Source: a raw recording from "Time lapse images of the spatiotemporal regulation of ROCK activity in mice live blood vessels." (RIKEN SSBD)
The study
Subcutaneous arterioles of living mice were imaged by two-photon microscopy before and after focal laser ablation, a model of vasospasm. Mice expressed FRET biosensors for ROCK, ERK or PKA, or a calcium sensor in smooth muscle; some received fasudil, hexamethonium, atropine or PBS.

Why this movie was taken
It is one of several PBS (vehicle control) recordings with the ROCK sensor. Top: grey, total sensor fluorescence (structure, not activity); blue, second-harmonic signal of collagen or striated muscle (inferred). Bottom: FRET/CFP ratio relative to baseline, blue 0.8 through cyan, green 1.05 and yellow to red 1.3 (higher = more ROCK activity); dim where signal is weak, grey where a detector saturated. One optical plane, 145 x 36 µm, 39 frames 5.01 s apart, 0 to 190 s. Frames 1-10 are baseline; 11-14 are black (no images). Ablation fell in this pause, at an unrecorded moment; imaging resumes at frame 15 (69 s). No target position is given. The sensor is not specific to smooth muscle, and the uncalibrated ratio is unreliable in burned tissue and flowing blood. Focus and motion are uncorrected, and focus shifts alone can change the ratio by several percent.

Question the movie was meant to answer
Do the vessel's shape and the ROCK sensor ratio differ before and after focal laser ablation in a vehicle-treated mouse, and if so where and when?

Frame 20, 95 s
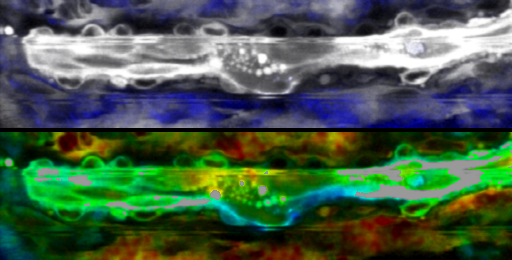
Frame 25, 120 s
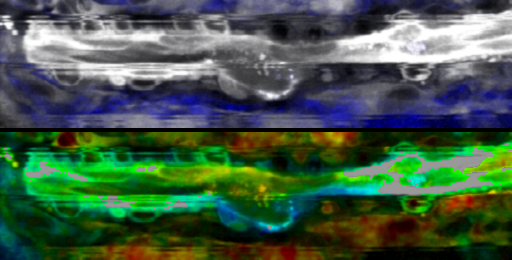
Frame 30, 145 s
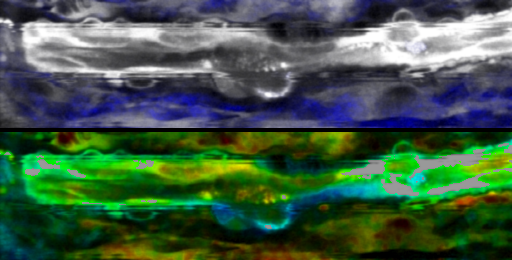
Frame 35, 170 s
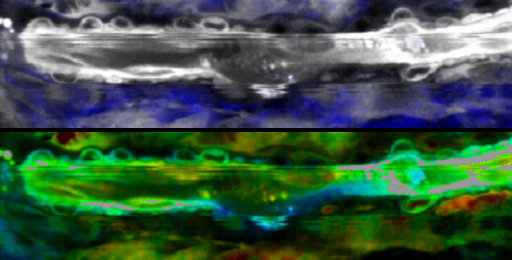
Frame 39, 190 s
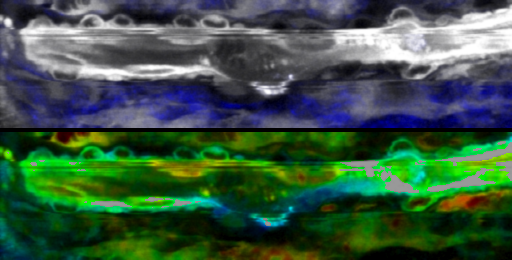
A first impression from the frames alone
The ratio rise appears to fill one wall cell from its wound-facing end and stop at its border. Seen: at 80-85 s the high ratio is limited to the end of this cell nearest the pouch. By 90-105 s it has extended along most of the cell, roughly 10-15 µm in about 25 s. From 105 s to the end the cell reads about 1.1-1.2 as a sharply outlined unit, while the next cell along the same wall stays near 1.05. Inference: a step at a cell border fits a cell-by-cell signalling response better than a smooth optical gradient from the burn. A slow front inside one cell would suit a diffusing or relayed wound signal acting on RhoA-ROCK. Cell identity is not established, and motion distorts several scans.

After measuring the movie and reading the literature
Sensor rise crosses a wall cell, without stopping
After a laser burn in a live mouse arteriole, the ROCK-sensor ratio in one cell-like oval of the wall opposite the wound rose first at its wound-facing end and evened out within about a minute, but it did not stop at the oval's edge: the neighbour rose too, later and less, and most of the apparent edge was already there before the burn.

First, what is missing. Whether the ratio reports ROCK here is untested, because no dead-sensor or fasudil recording was available, and the cells are not identified. The wound-end-first pattern is clear in one of three ovals tracked in this movie and partly repeated in one of five others.

After the burn a damaged pouch bulges from one wall and the lumen is squeezed almost shut. The first reader saw the ratio fill one cell in the opposite wall from its wound-facing end and stop at its edge. The first half stands for this oval; the second does not.

Tracked by its own shape, the oval showed no end-to-end difference at 70-75 s. Its wound-facing third then exceeded its far third by 0.06-0.11 for six frames, and the difference was nearly gone from frame 27 as the far third caught up; pixels matched for brightness agree. Along the wall the rise advanced 10.8 µm in 20 s. The oval held its place and pattern in frames 15-19, when the gradient appeared. A changing optical section is therefore less likely at the start, though it remains possible as the lumen reopens in frames 20-22.

The stop is mostly an illusion. The ratio already stepped up at that place before the burn. With baseline subtracted, the late rise falls gently from 0.115-0.130 in the oval to 0.083 in its neighbour, and the remaining step at the edge is within baseline noise. A partly saturated strip drawn grey sharpens the look. A brightness-matched comparison leaves room for a small extra step. The neighbour has a weaker, later gradient in the same direction.

Evidence against a simple wound-centred front is real. The lower-wall oval is lower, not higher, at its wound side. Stroma above the vessel rises almost everywhere at once. In another vehicle movie one oval rose wound-end first under heavy saturation and a second did not. In the fastest control, patches near and far seem to rise in place.

I give 50% to a graded, delayed rise that crosses the edge in this wall, and no mechanism is shown. Laser injury is known to send calcium waves through endothelium (abstract only), and calcium can raise ROCK activity in cultured fibroblasts. A delayed ROCK-sensor rise near a vessel wound is thus an expected kind of event. The slow spread across one wall oval is the part I did not find in print; the source paper could not be found.

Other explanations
1. Response of one cell with a barrier at its border: about 12%. For: sharp raw edge, brightness-matched extra step of 0.02-0.04. Against: edge present at baseline, subtracted step within noise, neighbour up 0.08.
2. Changing optical section, with an overlapping high-ratio cell (perhaps the blebbing one at x 205-285): about 18%. For: constriction cuts the wall obliquely, and the lumen reopens at frames 20-22. Against: the gradient appears in frames 17-19 while the tracked oval keeps its position and pattern; but correlation falls to 0.52-0.70 in frames 20-22, so the later part of the spread is less secure.
3. Non-ROCK ratio change (pH, burn autofluorescence, blood absorption, PKA cross-reaction): about 15% as the sole cause. For: larger, earlier, transient rise in stroma, and a falling ratio in the damaged rim. Nothing here excludes a contribution.
4. Brightness or saturation: under 5% for the front.

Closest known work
Nearest: PMC13738708 (opened; only the abstract is held). Laser injury gives an endothelial calcium wavefront that slows and ends about 200 µm away, with a distinct first-ring response, ATP dependence, and in vivo constriction with bidirectional waves. Same: laser-wounded vessel, spreading signal, constriction. Differs: calcium, far longer range, no ROCK readout in the abstract. Left as new: a slow, graded ROCK-sensor rise across one wall oval and into its neighbour.
PMC11548655 (opened at passages): ionomycin raises a ROCK sensor in fibroblasts; notes PKA cross-reaction of an earlier two-colour ROCK sensor. No wound or vessel.
PMC6125323 (not opened; search abstract): histamine and thrombin raise calcium and activate RhoA at endothelial junctions. Cultured cells.
PMC7383902 (opened at passages): review of intravital FRET; RhoA-family sensors in tumours, no arteriole wound in the passages.

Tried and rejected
Tests the claim needs but lacks: non-responsive sensor, fasudil movie, endothelial marker, z-stack; none were available here, so the ROCK and endothelial readings stay untested. Line-by-line registration was not done; rigid tracking replaced it. Per-frame logistic front fits were unstable (widths of 1-75 µm); a threshold and thirds were used. A 0-12 px baseline shift changes nothing. Tracking slipped to other features in a few frames (frames 5, 7 in one baseline run; frames 17, 24, 38 of the neighbour and 15-19 of the lower oval), which are not used. Could processing make it? The movie has spatial smoothing, and the ratio is scaled to one baseline median; smoothing blurs edges and bleeds across a few pixels but is the same in every frame, so it cannot create a gradient that appears and fades. There is no time averaging. Single-plane imaging could contribute (rival 2), and my fixed wall band changes rows at frames 20 and 22, which is why the oval was also tracked. The hexamethonium movies were not opened.

